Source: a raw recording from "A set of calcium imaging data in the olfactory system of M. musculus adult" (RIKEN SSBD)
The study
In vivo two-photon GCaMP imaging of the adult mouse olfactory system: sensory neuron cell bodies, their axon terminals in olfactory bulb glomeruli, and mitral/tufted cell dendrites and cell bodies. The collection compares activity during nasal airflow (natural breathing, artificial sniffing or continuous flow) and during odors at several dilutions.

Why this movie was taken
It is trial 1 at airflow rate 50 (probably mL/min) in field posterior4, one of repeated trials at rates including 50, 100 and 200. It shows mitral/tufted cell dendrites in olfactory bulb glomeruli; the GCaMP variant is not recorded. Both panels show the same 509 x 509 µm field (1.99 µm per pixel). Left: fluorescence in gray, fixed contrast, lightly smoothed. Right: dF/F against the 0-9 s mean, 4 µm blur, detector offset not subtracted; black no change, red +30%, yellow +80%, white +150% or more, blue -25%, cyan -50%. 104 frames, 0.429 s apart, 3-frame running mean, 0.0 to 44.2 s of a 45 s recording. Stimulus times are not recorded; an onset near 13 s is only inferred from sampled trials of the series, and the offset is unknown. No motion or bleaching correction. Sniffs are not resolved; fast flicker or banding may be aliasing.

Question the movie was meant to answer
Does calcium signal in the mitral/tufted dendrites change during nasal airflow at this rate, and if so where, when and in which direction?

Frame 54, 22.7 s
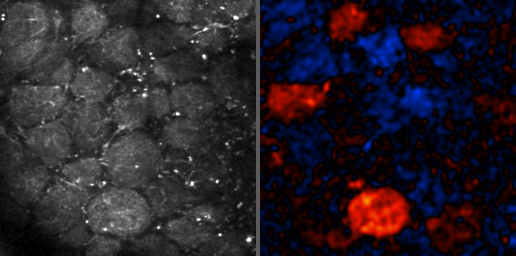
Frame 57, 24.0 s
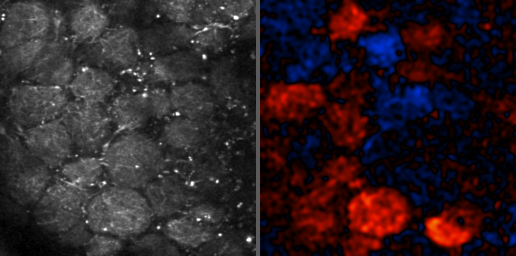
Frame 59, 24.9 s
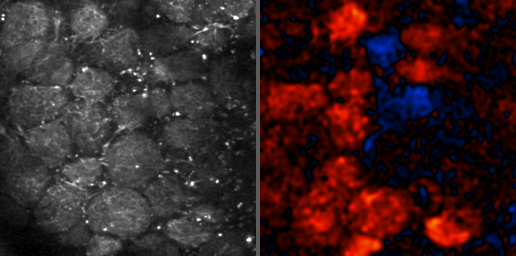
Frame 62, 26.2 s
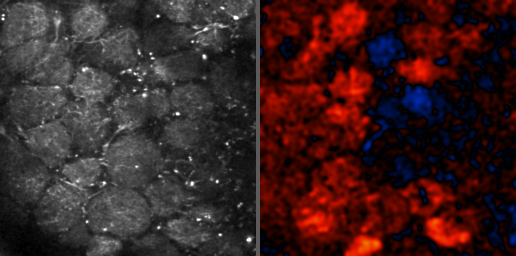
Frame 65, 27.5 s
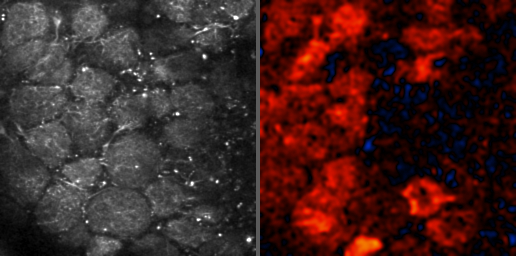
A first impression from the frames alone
A second wave about 10 s after onset excites a largely different set of glomeruli. Frames: at 23.6-24.9 s many mitral/tufted tufts that were quiet or lowered at 13.7 s rise by about 20-50%. The early bottom-edge glomerulus stays silent, and the large lower-middle one loses its calcium over the same seconds. The active bottom-edge and lower-left territories lie next to the ones that answered at onset. Earlier notes: three repeats at this rate and one at a higher rate show the wave at the same time. Inference: this is a population OFF response to the end of flow, through release from interneuron inhibition or rebound firing. The background mentions no OFF response. Returning natural breathing or odor-bearing room air could also cause it.

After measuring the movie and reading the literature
Smell-centre calcium rises again when airflow stops
In one field of mouse olfactory bulb, about ten seconds after nasal airflow began and probably when it was switched off, calcium rose in many odor-processing units, most of which had stayed quiet at the start, in similar places in all six recordings examined.

Mitral and tufted cells carry the output of the olfactory bulb, and their dendrites fill glomeruli that each receive one receptor type. Nasal airflow here begins near 13 s and excites a set of glomeruli strongly but mostly briefly. The first reader noticed a second wave near 23.6 s. It is real. The second bottom-edge glomerulus goes from -5% to +67%, the territory below the upper-right tuft from -9% to +43%, and middle and lower-left glomeruli reach 27-40%, against baseline noise of 4-5%. 

It repeats in all five other movies opened, though all come from one field. Of 120 region-trials (20 regions, six movies), 67 rise by more than 15% of baseline, and nine regions do so every time. Five main wave regions reach half-rise between 23.35 and 24.68 s in every movie. Maps correlate at 0.89-0.91 among trials at 50 and 100, 0.98 between the two at 200, and about 0.5 between these groups. Pixels chosen on two trials rise in four held-out movies. Smoothing over three frames cannot create such a wave; drift and dark controls are negative.

That the wave marks the end of flow is inferred: duration was never varied and no valve trace exists. The best evidence is that in both rate-200 movies the early bottom-edge glomerulus stays near +185% until 22.7 s and then collapses, while a quiet glomerulus rises within 0.3 s of it. This is one glomerulus in two movies. Other sustained glomeruli are less clean: the upper-right tuft is already fading before 23 s at lower rates, and the lower-middle one rises again later at rate 200.

The first reading needs narrowing. Of the 67 rises, 52 were in regions quiet at onset, but 12 were in strong onset responders, so the sets overlap. Only 47 of 120 region-trials exceed baseline by 15%, three regions consistently. Adjacency to onset glomeruli is no more than chance. Release from inhibition is untested and poorly supported: only 17 of 50 suppressed region-trials overshoot, some overshooting regions were never suppressed, and deeper suppression at rate 200 brings no greater overshoot. Changed sensory input, from breathing, room air or recovery from adaptation, explains the timing at least as well; offset responses caused by sniff bursts are known in awake mice.

OFF calcium responses to odor are known in mouse bulb, in about 2% of responding glomerular regions in the nearest paper opened. What remains new is a widespread, repeatable rise in mitral/tufted dendrites after airflow. The probable source, Iwata et al. 2017, and Wu et al. 2017 could not be read, so novelty is limited. Sensory-terminal imaging with flow duration varied would decide its origin.

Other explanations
1) Sensory input changes at flow end (breathing resumes, room-air odor, pressure or direction, recovery from adaptation). For: switches at the same time, repeats, picks its own glomeruli, and does not need suppression. Against: simple return to the baseline breathing state should not exceed baseline, though only 47 of 120 region-trials do by >0.15. About 45%, untested; includes odor from tubing or valve closing, for which no blank exists. 
2) Fixed delay after onset or slow network rhythm. For: duration never varied. Against: the rate-200 shut-off in the same second (2 of 2 movies) and very different preceding activity by rate. About 12%. 
3) Spontaneous activity or arousal. For: 8 of 120 region-trials fluctuate as much before the stimulus. Against: same second in 6 of 6 movies, and spontaneous maps do not correlate consistently (r -0.38 to +0.38). <1%. 
4) Processing or optics. The 3-frame running mean smears times by about 0.43 s but cannot create a 10-s-delayed, region-specific rise. Averaging windows could mix decay with rise; frame-by-frame traces show the rise directly. The baseline choice could shift the size of 'overshoot' but not the 20-22.7 to 25-28 s change, seen in the gray panel. Drift is <0.4 px, dark areas are flat, and there is no splice. Excerpting to one field could exaggerate generality. About 2%. 
5) Adjacent-surround rebound: spatial test negative in 6 of 6.

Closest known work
Nearest opened: PMC3578271, two-photon imaging of mouse bulb; OFF calcium responses to odor offset, proved by varying duration; 2% of 91 responding glomerular regions, 3% of responding juxtaglomerular cells. Same: OFF calcium signal in the glomerular layer. Differs: odor, juxtaglomerular cells, rare, duration tested. Left as new: a widespread rise in mitral/tufted dendrites at the presumed end of airflow, with a repeatable map, in one field. 
PMC4219419 (opened): mitral cells occasionally show odor OFF responses (it cites Davison and Katz 2007, Kato 2012), rare in glomerular interneurons, none in almost 1000 tufted cell-odor pairs. Differs: odor. 
PMC3610170 (opened): mitral/tufted imaging; in awake mice odor offset can give apparent responses through sniff bursts; supports rival 1. 
PMC3027679 (opened): deodorized flow ON vs OFF in double-cannulated rats; 12 air-sensitive of 45 mitral cells; passages read do not report an offset wave. 
PMC12506969 (opened): airflow activates bulb inhibitory neurons in proportion to rate, then falls to baseline. 
PMC8059884 (opened): diverse glutamate input onto mitral/tufted dendrites, some outlasting odor. 
PMC13116878 (opened): nostril plugging lowers basal glomerular activity. 
PMC5719977 (opened): odor backgrounds; no offset passage found. 
PMC8691435 (opened): airflow in bee antennal lobe; no offset passage found. 
PMC6596515 (Wu et al. 2017, airflow patterns in the bulb; not open): unread and may report offset.

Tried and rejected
Baseline noise, drift and duplicated frames. Neighbour rule: no closer than chance in 6 of 6 movies. Suppression depth predicting a larger later level: not supported, sign if anything opposite; the strong negative correlation of late level with rise (-0.63 to -0.88) is partly built in, since the rise is measured from that level. A straight edge in the wave map near column 104 was checked as a seam: its position varies with row and it vanishes in the bottom rows, so it follows glomerular borders. Searches for airflow OFF responses found none in open papers.

